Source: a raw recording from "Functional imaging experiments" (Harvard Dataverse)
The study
27 tethered flies, each expressing two fluorescent proteins in one mushroom body output neuron type (MBON03, MBON04 or MBON22), were imaged by two-photon microscopy in five 5-minute trials: alone, before, during, and 1 h and 2 h after a second fly entered. Flies were single-housed, group-housed, or single-housed with no second fly introduced (inferred from labels).

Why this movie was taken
It is trial 2 of 5 for one adult female, apparently single-housed, head-fixed on an air-supported ball; the second fly is in a waiting room, out of sight. There is no timed stimulus, and walking is not shown. Three panels show one field of MBON22 (MBON-calyx) neurites: top, green, GCaMP6s (calcium); middle, GCaMP6s dF/F, black (0 or less) to pale yellow (2 or more), relative to each pixel's 20th percentile; bottom, magenta, tdTomato, a calcium-insensitive structural marker. Single plane, 0.386 µm/pixel, orientation unknown; 300 frames 1.00 s apart, each the mean of 8 raw frames, aligned on tdTomato and smoothed. Focal drift, deformation and bleaching are uncorrected, so changes shared with tdTomato may not be calcium. The authors excluded the first minute because laser-scanning onset appeared to affect fluorescence.

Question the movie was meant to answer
Does calcium in MBON22 neurites change over these five minutes, where and when, and is any change absent from tdTomato?

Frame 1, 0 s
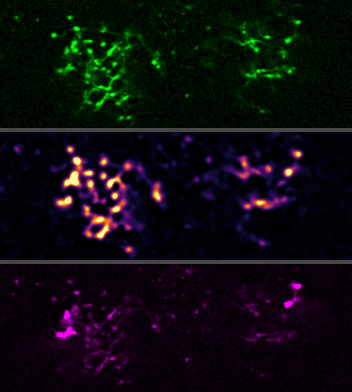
MBON22, the calyx mushroom body output neuron, is filmed as fine neurites bearing bead-like swellings, gathered into a dense network and a sparser group some distance away. A single optical plane cannot show how the two connect or whether they belong to opposite hemispheres. From other work, Kenyon cells carry odour and other sensory information through the mushroom body, and output neurons pool their activity and pass it on to guide behaviour. Synaptic input depolarises the neuron and calcium enters through channels, so GCaMP6s brightens, lagging and smoothing the underlying activity. The experiment probes this calcium while the fly is on the ball and the second fly is still out of sight, so it gives a baseline for the later encounter.

At the start, GCaMP6s is well above its own low reference in most labelled neurites, with dF/F near or above 2 in many swellings of the dense network and generally lower in the sparser group. Calcium may therefore be high across the arbor, but laser onset, or later loss of focus or bleaching lowering the reference, could also produce this. tdTomato marks much of the same arbor, and only its later course can separate these possibilities.

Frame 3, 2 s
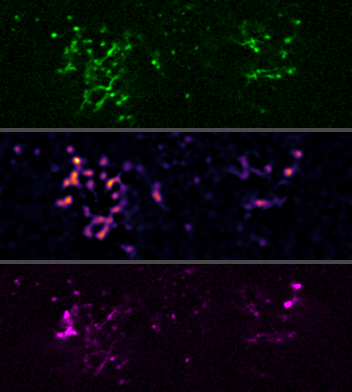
MBON22's neurites lose GCaMP6s signal in both groups within two seconds of scanning, most likely as a response to laser onset rather than because spontaneous drive has ended. Raw GCaMP6s falls by about a third in the dense network, most of it in the first second, and many swellings go from dF/F near 2 to roughly 1. tdTomato falls too, by about a fifth, so bleaching or a slight focal shift explains part of the loss. In this fly's other four trials GCaMP6s also drops relative to tdTomato as scanning starts, which ties the fall to the scan. The light could alter the fly's state or MBON22's input, or the indicator itself could be adjusting to it.

The pair of swellings at the edge of the sparser group loses about 40% of its GCaMP6s while their tdTomato still looks strong. The unsaturated margin of that tdTomato weakens by about a quarter, however, so display saturation hides a real loss there and a calcium fall in the pair is only partly supported.

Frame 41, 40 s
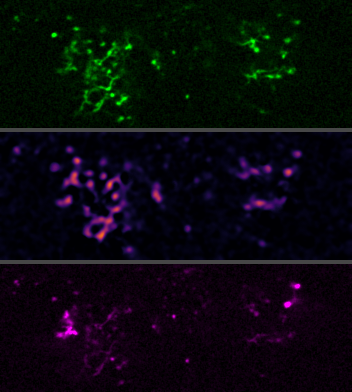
MBON22's fine neurites go through a dip and recovery in GCaMP6s that is probably tied to laser onset, while its tdTomato-bright structures carry an additional calcium wave. In the dense mesh and the sparser group, GCaMP6s keeps falling to about 6 s, then recovers by about 16 to 20 s as tdTomato stays nearly level. The other four trials of this fly show the same dip within 8 s of scan onset and a similar recovery, so spontaneous input need not be involved.

A broad peak follows at 16 to 25 s, broken by brief shifts of the arbor near 13 and 20 s. From 23 to 27 s mesh GCaMP6s falls by about a fifth and so does tdTomato, so that drop is mostly movement. In the tdTomato-bright cluster at the dense network's outer edge, GCaMP6s halves while tdTomato loses only a fifth, and the sparser group's paired swellings also lose more GCaMP6s than tdTomato. Calcium probably rose and cleared in these structures, perhaps from input they share or as a delayed response to the laser. From 27 to 40 s neither marker changes much.

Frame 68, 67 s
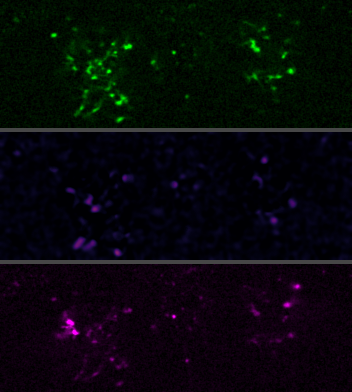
MBON22's arbor moves in and out of the optical plane here, and this explains most of the rises and falls in GCaMP6s dF/F. dF/F is high at 49 to 51 s, low near 56 s, high again at 58 s, then falls through 62 s to near its reference by 67 s. Across the mesh and the sparser group's neurites, tdTomato falls and recovers alongside, with fine branches breaking into beads at 56 and 67 s and rejoining at 58 s. These swings therefore do not show a shared change in synaptic drive, although a small one could be hidden.

The last fall includes a probable calcium loss in two places. Between 51 and 67 s the tdTomato-bright cluster of the dense network loses more than half of its GCaMP6s but only about an eighth of its tdTomato. The sparser group's paired swellings lose about two thirds of their GCaMP6s but only a third of the tdTomato at their margins. Calcium clearing in both would fit waning input to structures in the two groups, with focal loss adding to the drop.

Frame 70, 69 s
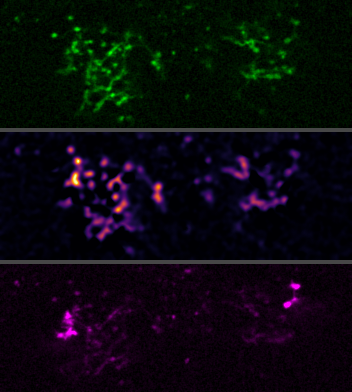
MBON22's arbor has most likely shifted abruptly through the optical plane, so this sudden rise in GCaMP6s dF/F is not good evidence of a calcium burst. Little changes from 67 to 68 s. Within the next second, both markers replace isolated swellings with a more continuous mesh in the dense network and longer neurites in the sparser group. Over the mesh, GCaMP6s gains about a sixth and tdTomato about a fifth. GCaMP6s also fades in several swellings that were bright before, which uniform calcium entry would not do. The brain probably moved with a body movement, such as a muscle contraction or a change in walking, though none is shown. A small simultaneous calcium rise cannot be excluded.

The sparser group's paired swellings stand apart: tdTomato returns strongly, with a thin neurite joining them, yet GCaMP6s recovers only weakly. That supports calcium there still being lower than at the start.

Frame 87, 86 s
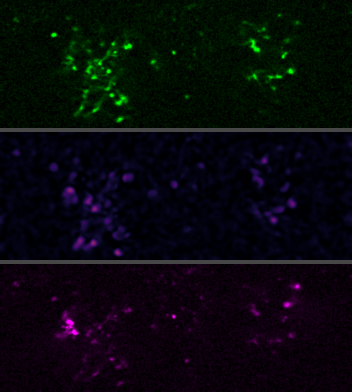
MBON22 probably has a brief calcium rise in its tdTomato-bright structures here, not across the whole arbor, before another shift through the optical plane. In the dense mesh GCaMP6s dips at 75 to 77 s, rises at 78 s and declines by 82 s, but tdTomato does the same and the two stay proportional to within about 2%. That fluctuation is therefore best explained by small movements. The sparser group's paired swellings and the dense network's bright cluster behave differently. Their GCaMP6s jumps at 78 s by half and a third respectively, partly because they come into better focus. By 82 s it is about 40% and 20% lower than at 76 s, although tdTomato in both is at the same level as then. Calcium clearance and GCaMP6s unbinding would give such a decline after a few seconds of input, though what drives it is not shown.

The drop by 86 s is different: both markers lose the mesh and show other swellings, and the paired swellings dim in tdTomato. Some newly focused swellings are bright in GCaMP6s yet low in dF/F, probably because their reference was set in a similar plane. That collapse is not evidence of MBON22 falling silent.

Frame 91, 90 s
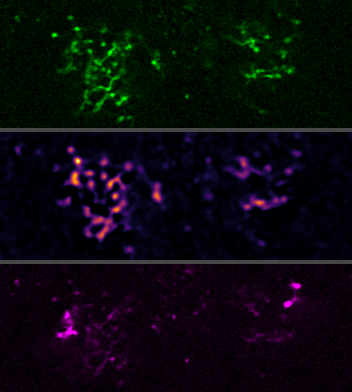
MBON22's arbor is most likely swinging back to its earlier position in the optical plane, so this steep rise in GCaMP6s dF/F is not good evidence of renewed calcium entry. From 86 to 88 s the arbor goes slightly further out, with the sparser group's paired swellings fading in tdTomato. It then returns in about two seconds, partly by 89 s and nearly fully by 90 s, when the dense network's mesh, the sparser group's long neurites and the thin link between the paired swellings reappear in tdTomato. As the mesh gains GCaMP6s, the swellings prominent at 88 s fall to or below their reference, as exchange of neurites in focus predicts.

The return repeats the one at 69 s, which suggests the brain shifts between two positions, perhaps with recurring body movements that are not shown. The paired swellings brighten strongly in tdTomato but only modestly in GCaMP6s, which argues against a large arbor-wide calcium rise, though a smaller one could be hidden.

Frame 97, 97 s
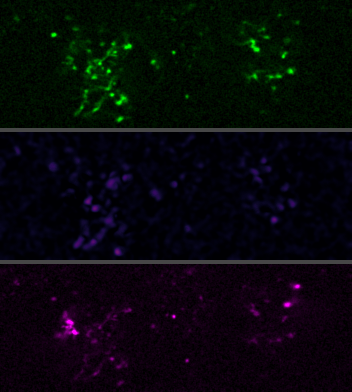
MBON22's arbor probably slides partway out of the optical plane again, so the low GCaMP6s dF/F at 97 s is not clear evidence that the neuron has quietened. GCaMP6s dF/F roughly halves in both groups by 91 s, is lowest at 92 s, rebounds at about 93 to 94 s, then falls again through 96 and 97 s. The early dip and rebound leave most of the mesh in view, but tdTomato falls and recovers in step there, so small movements account for it without a calcium change.

The last fall is clearly displacement: tdTomato loses the link between the paired swellings, and the sparser group's long neurite breaks into beads. Several GCaMP6s swellings remain bright while their dF/F is low, probably because their reference came from a similar plane. Calcium is probably low, however, in the paired swellings and the dense network's bright cluster. At 94 to 95 s their GCaMP6s is about a third below its 76 s level although their tdTomato is much the same. The brain also seems to pass through intermediate depths rather than simply switching between two positions.

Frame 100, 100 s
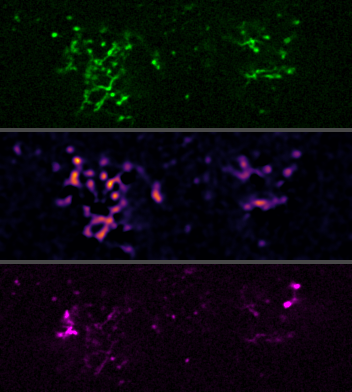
MBON22's arbor most likely jumps back through the optical plane between 99 and 100 s, so the sudden GCaMP6s dF/F rise is again weak evidence for calcium entry. From 97 to 99 s tdTomato keeps almost the same branch pattern and GCaMP6s changes little, with dF/F low in both groups. In that fairly stable plane, MBON22 shows no clear calcium event, though low dF/F there does not establish silence.

In the next second tdTomato regains the link between the sparser group's paired swellings and a more continuous long neurite, while the dense network's strong cluster changes shape. GCaMP6s dF/F climbs to roughly 1 or more along mesh branches, but swellings bright at 99 s fade, some to their reference or below. This exchange fits different neurites entering focus, probably with a body movement that is not shown. The paired swellings rise moderately in GCaMP6s as tdTomato strengthens, so a smaller calcium increase could be hidden.

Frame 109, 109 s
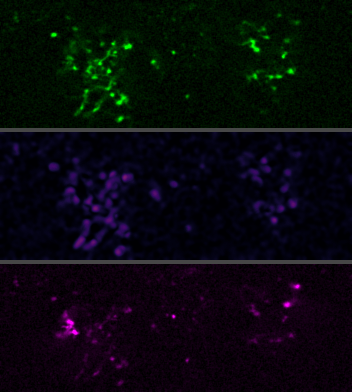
MBON22 probably holds raised calcium in its tdTomato-bright structures from 101 to 105 s, while the mesh shows no calcium change that can be separated from movement. In the dense mesh GCaMP6s declines by about a tenth over these seconds, and tdTomato declines by the same fraction. The sparser group's paired swellings do the opposite: their GCaMP6s rises slightly to a peak at 103 to 104 s as the tdTomato at their margins falls by about a fifth. The dense network's bright cluster likewise gains about 15% with little tdTomato change. A local rise shared by these two structures fits better than a tilt of the tissue, because they lie in different groups.

From 106 to 109 s, displacement becomes the stronger explanation. tdTomato's cluster changes shape, the paired swellings lose their link and the long neurite breaks into beads. dF/F dims over the mesh but rises in swellings that were below reference at 100 s. Calcium in the pair may clear during these seconds, but focus fades with it. This drift takes about three seconds, unlike the earlier jump, and does not show MBON22 falling silent.

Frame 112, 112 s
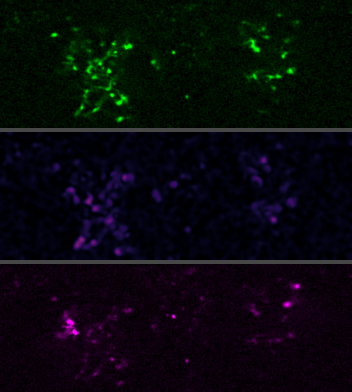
MBON22 shows no arbor-wide calcium event here, and the small GCaMP6s changes mostly follow a slight further displacement. By 110 s GCaMP6s dF/F drops along many fine branches of the dense network and more weakly in the sparser group, stays low at 111 s and recovers only partly by 112 s. The raw loss in the mesh is about 8%, with a 5% loss of tdTomato, and the branch pattern stays nearly the same, so this is no repeat of the large jumps. Branch tips at the dense network's edge rise at 110 s as their neighbours fall, and they gain in tdTomato as well, which points to a small depth change rather than different calcium levels in separate branches.

The sparser group's paired swellings lose about 30% of their GCaMP6s by 110 s, while the tdTomato at their margins weakens by about 15%. A modest calcium decline there is possible, but such structures could also dim this much as they leave focus.

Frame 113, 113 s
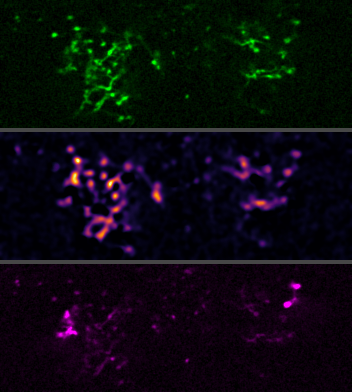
MBON22's arbor most likely jumps back through the optical plane within this one second, so the steep rise in GCaMP6s dF/F is again poor evidence for a burst of calcium entry. tdTomato regains the link between the sparser group's paired swellings and a more continuous long neurite, and the dense network's strong cluster changes shape. GCaMP6s fills in mesh branches and a thin neurite leading to the swelling beside the dense network, with dF/F above 1 in many places. Meanwhile, branch tips and several swellings visible at 112 s fade to their reference, an exchange that uniform calcium entry would not produce.

The paired swellings gain GCaMP6s, but tdTomato strengthens there too, so a smaller calcium rise could be hidden. This resembles the returns at 69, 90 and 100 s. Their irregular spacing suggests intermittent body movements shifting the brain, though none is shown, and a bout of movement could also change MBON22's input.

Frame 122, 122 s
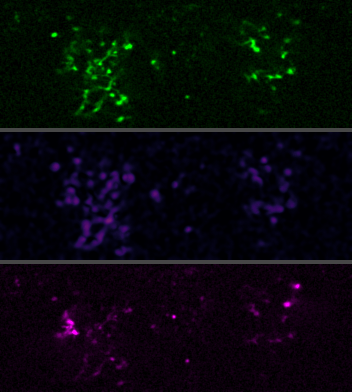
MBON22's arbor most likely settles partway out of the optical plane over these nine seconds, while its tdTomato-bright structures probably have a brief calcium rise. GCaMP6s dF/F falls by roughly half in both groups by 115 s. The first drop is largely displacement, because tdTomato loses much of the link between the paired swellings and the dense network's bright cluster changes shape. By 118 s the mesh gains about 9% in GCaMP6s and 7% in tdTomato, so its rebound is explained by a small return toward focus.

The paired swellings and the bright cluster rebound far more. From 115 to 118 s GCaMP6s doubles in the pair and gains about three quarters in the cluster, while tdTomato there rises by only about a sixth and a twentieth. Both fall again by 120 s. A short shared input to structures in the two groups is plausible, although a little of the gain is focus. From 119 s displacement becomes clearer again: the long neurite breaks into beads and the dense network's edge swellings re-emerge in both markers. MBON22 is not shown to fall silent.

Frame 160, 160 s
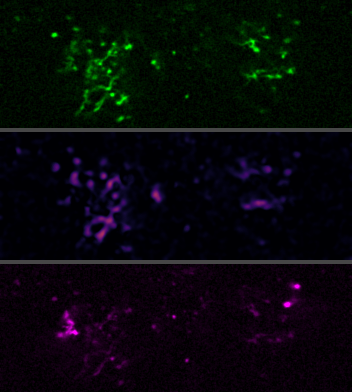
MBON22's arbor most likely swings back and forth through the optical plane several times here, so the losses of GCaMP6s dF/F near 125, 141 and 154 s are not evidence of the neuron falling silent. At the two deepest, 141 and 154 s, the mesh and the swelling beside the dense network drop to near reference while the same branch tips and central swellings brighten, and tdTomato's bright cluster becomes more compact. By 131, 147 and 160 s the cluster, mesh and sparser group's long neurite return to similar shapes. This repetition suggests the brain revisits similar depths, perhaps as unseen body movements recur. GCaMP6s in the mesh follows tdTomato throughout.

Calcium in the sparser group's paired swellings and the bright cluster probably falls over this time. Both are raised near 131 s. By 147 s GCaMP6s is about 30% lower in each, although tdTomato is unchanged in the cluster and stronger at the margins of the pair. At 160 s the pair is still barely visible in GCaMP6s despite strong tdTomato, so its input has probably waned.

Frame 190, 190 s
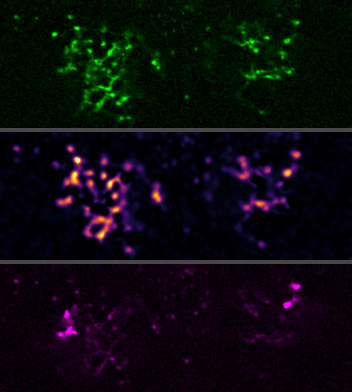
MBON22's arbor spends much of this interval displaced from its early depth, and calcium then probably rises in its tdTomato-bright structures as the arbor returns. At 165, 170 and 175 to 180 s the mesh and the swelling beside the dense network lie near reference while the familiar branch tips stay raised and tdTomato's cluster is compact. For about two seconds near 171 s both markers regain the mesh, the long neurite and the strong paired swellings, then lose them again. The pair stays dim in GCaMP6s on that return, so its calcium is low rather than merely out of focus.

The mesh comes back from about 181 s. By 186 s the paired swellings and the bright cluster have brightened strongly, and by 190 s GCaMP6s is almost double its 161 s level in the pair and about two thirds higher in the cluster. tdTomato in both is only about a tenth stronger. The mesh gains about a fifth in GCaMP6s and a tenth in tdTomato, so displacement accounts for much of its change. Added calcium in structures of both groups, perhaps from shared input, is the best reading, although a slight tilt of the tissue could contribute.

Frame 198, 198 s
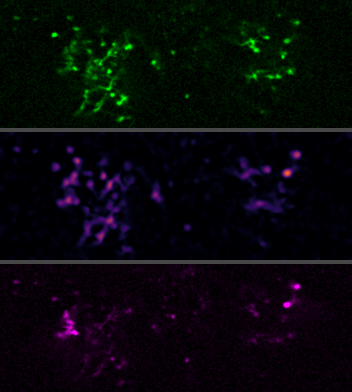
MBON22 probably has a calcium peak in its tdTomato-bright structures at 193 s, which wanes over several seconds while the mesh mainly follows movement. GCaMP6s dF/F roughly halves by 191 s, is at least as high as before at 193 s, then declines to 198 s. In the dense mesh tdTomato dips, rebounds and declines in the same proportion, so no calcium change can be separated there.

The sparser group's paired swellings and the dense network's bright cluster change much more. From 191 to 193 s the cluster gains nearly 60% in GCaMP6s against about 20% in tdTomato. It and the pair then fall gradually, and both are still bright at 197 s, when tdTomato in them is slightly below its 191 s level but GCaMP6s is higher. Continued input that wanes, with slow calcium clearance and GCaMP6s unbinding, would keep them bright after the peak. The long neurite meanwhile fades with its tdTomato. From 197 to 198 s displacement is clearer, as the loop of neurites in the dense network opens, tdTomato's cluster changes shape and an edge swelling brightens while its neighbours dim.

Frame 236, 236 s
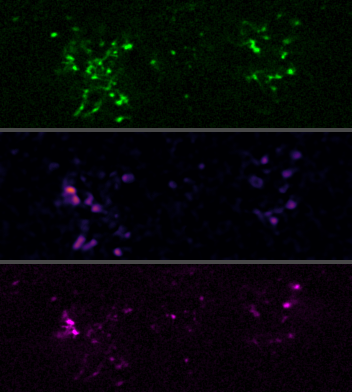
MBON22 probably keeps calcium raised and fluctuating in its tdTomato-bright structures through this interval, while the arbor repeatedly moves through the optical plane. The dense mesh brightens at 211 s, loses form at 212 s, peaks at 214 s and dims through 217 and 219 s. tdTomato changes in nearly the same proportion, so these steps are mostly movement, as is the loss at 204 s.

The sparser group's paired swellings and the dense network's bright cluster rise further at 214 s. They rise again near 229 s, when GCaMP6s is about 30% higher than at 223 s in the pair and 20% higher in the cluster, with tdTomato almost unchanged. Such a rise in structures of both groups fits renewed shared input. From 230 to 236 s the mesh fades toward its reference as the familiar branch tips re-emerge, which is displacement. The two swellings in the bright cluster nevertheless keep high dF/F at 236 s. tdTomato is concentrated in the same two spots, so better focus contributes, but GCaMP6s in the cluster relative to tdTomato is still as high as at 223 s, so calcium there probably remains raised.

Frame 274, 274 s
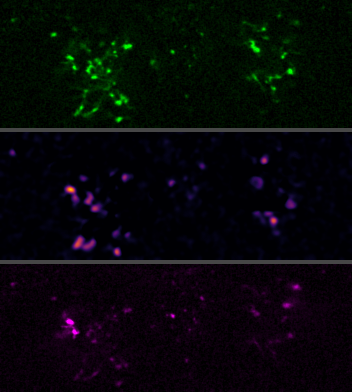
MBON22's calcium probably ebbs from 236 to about 264 s in the sparser group's paired swellings and the dense network's bright cluster, then partly recovers by 268 s. At 236, 242, 255 and 261 s tdTomato shows similar depths, yet GCaMP6s relative to tdTomato falls by nearly half in the pair and by over a third in the cluster. The mesh keeps nearly the same proportion between the two markers, so GCaMP6s bleaching does not readily explain the loss. Waning input shared by these structures fits.

The swings on top of this come largely from movement. At 249, 258, 268 and 274 s the pair dims in tdTomato as other puncta emerge between the groups. At 260 and 262 s the arbor briefly swings back, with faint mesh and strong tdTomato in the pair, but GCaMP6s in the pair stays weak. The 268 s rise is not all movement: the arbor lies about as far out as at 258 s, yet GCaMP6s relative to tdTomato is about a quarter higher in the cluster and somewhat higher in the pair. The cluster stays raised at 274 s, so calcium there has probably returned in part.

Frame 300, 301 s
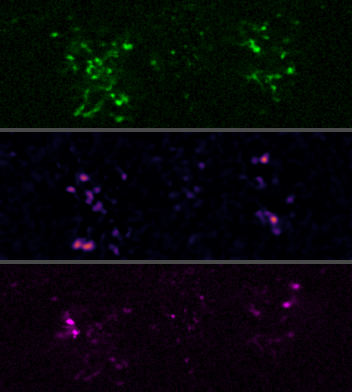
MBON22 probably keeps some calcium in the dense network's bright cluster until about 294 s and loses it in the last seconds, while small shifts of the arbor produce most other changes. From 274 to 292 s GCaMP6s in the cluster, relative to tdTomato, stays about as high or higher, despite brief movements near 278 and 288 s that bring back faint mesh and strengthen the sparser group's paired swellings in tdTomato. The branch tips rise as the pair dims at 297 s, then fall as it recovers at 301 s, which is displacement.

Between 292 and 297 s GCaMP6s in the cluster falls by over a quarter with little change in its tdTomato. At 301 s tdTomato has a pattern similar to that at 273 to 278 s, yet the cluster's GCaMP6s is almost 40% lower than then. The pair ends near its GCaMP6s reference, although the tdTomato at its margins has partly recovered. Calcium in both has therefore probably fallen, which lost focus or bleaching alone does not readily explain, because the mesh keeps nearly the same proportion of GCaMP6s to tdTomato. Silence of the whole neuron is not established.

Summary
MBON22 pools Kenyon cell activity, known from other work. Input depolarises it, calcium enters and GCaMP6s brightens, then dims as calcium is cleared. Here two kinds of structure behave differently. The fine mesh and long neurites of both groups dip in GCaMP6s to about 6 s after scanning starts and recover by about 20 s, as in every trial of this fly. After that their GCaMP6s follows tdTomato closely. The tdTomato-bright structures, a cluster at the edge of the dense network and paired swellings at the edge of the sparser group, probably have calcium changes of their own. These are raised near 16–25, 78, 101–105 and 118 s, low at about 91–99 and 161–180 s, and raised again from 186 s with a peak at 193 s. They are high near 214 and 229 s, ebb by 261–264 s, and partly recover by 268 s, mainly in the cluster, before falling at the end.

The largest swings came from the arbor crossing the optical plane. Abrupt returns at 69, 90, 100, 113 and 171 s, and losses near 86, 125, 141 and 154 s, exchanged one set of neurites for another in both markers.

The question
Partly. In the mesh and long neurites, once depth is taken into account using tdTomato, the GCaMP6s left unexplained after the first half minute varies by only about 5%, so no clear calcium event is shown there. The early dip and recovery are absent from tdTomato but are probably a laser-onset effect and lie in the excluded minute. In the paired swellings and the cluster, GCaMP6s changes by tens of percent while tdTomato is nearly matched. The clearest cases are the 76–82 s fall, the 101–105 s and 115–118 s rises, the rise between 161 and 190 s, the 223–229 s rise, the 236–261 s ebb and the final fall. tdTomato saturates there, so its unsaturated margins were used, and a tilt could still mimic part of the change. Without walking data or an axial record, neither cause nor true amplitude is established.

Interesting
1. The cluster and the pair lie in different groups, yet their GCaMP6s varies together once tdTomato-based depth is accounted for (correlation about 0.9 in each of this fly's five trials), and less closely with the mesh. There is one MBON-calyx neuron per hemisphere (PMC4273436), so these could be matching compartments of left and right cells, branches of one cell, or other cells labelled by the driver. The co-variation is fairly certain, its anatomy a guess. Tracing each structure to its cell body, with fast volumetric imaging, would test this.

2. The arbor revisits similar depths (86 and 109 s; 90 and 113 s), sometimes jumping within a second. Body movements may shift the brain, and walking could change MBON22's input at the same moments. The recurrence is fairly certain, its cause is not. Synchronised video of the ball, legs and proboscis with volumetric imaging would separate the two.

3. The same structures are strong in tdTomato but weak in GCaMP6s, though their GCaMP6s changes most. They could have low resting calcium, or be sites where tdTomato accumulates. The mismatch is clear, its meaning a guess. Saturating calcium with ionomycin would show whether their GCaMP6s is scarce or merely unbound, and high-resolution stacks with antibody staining would compare protein levels and neurite shape.

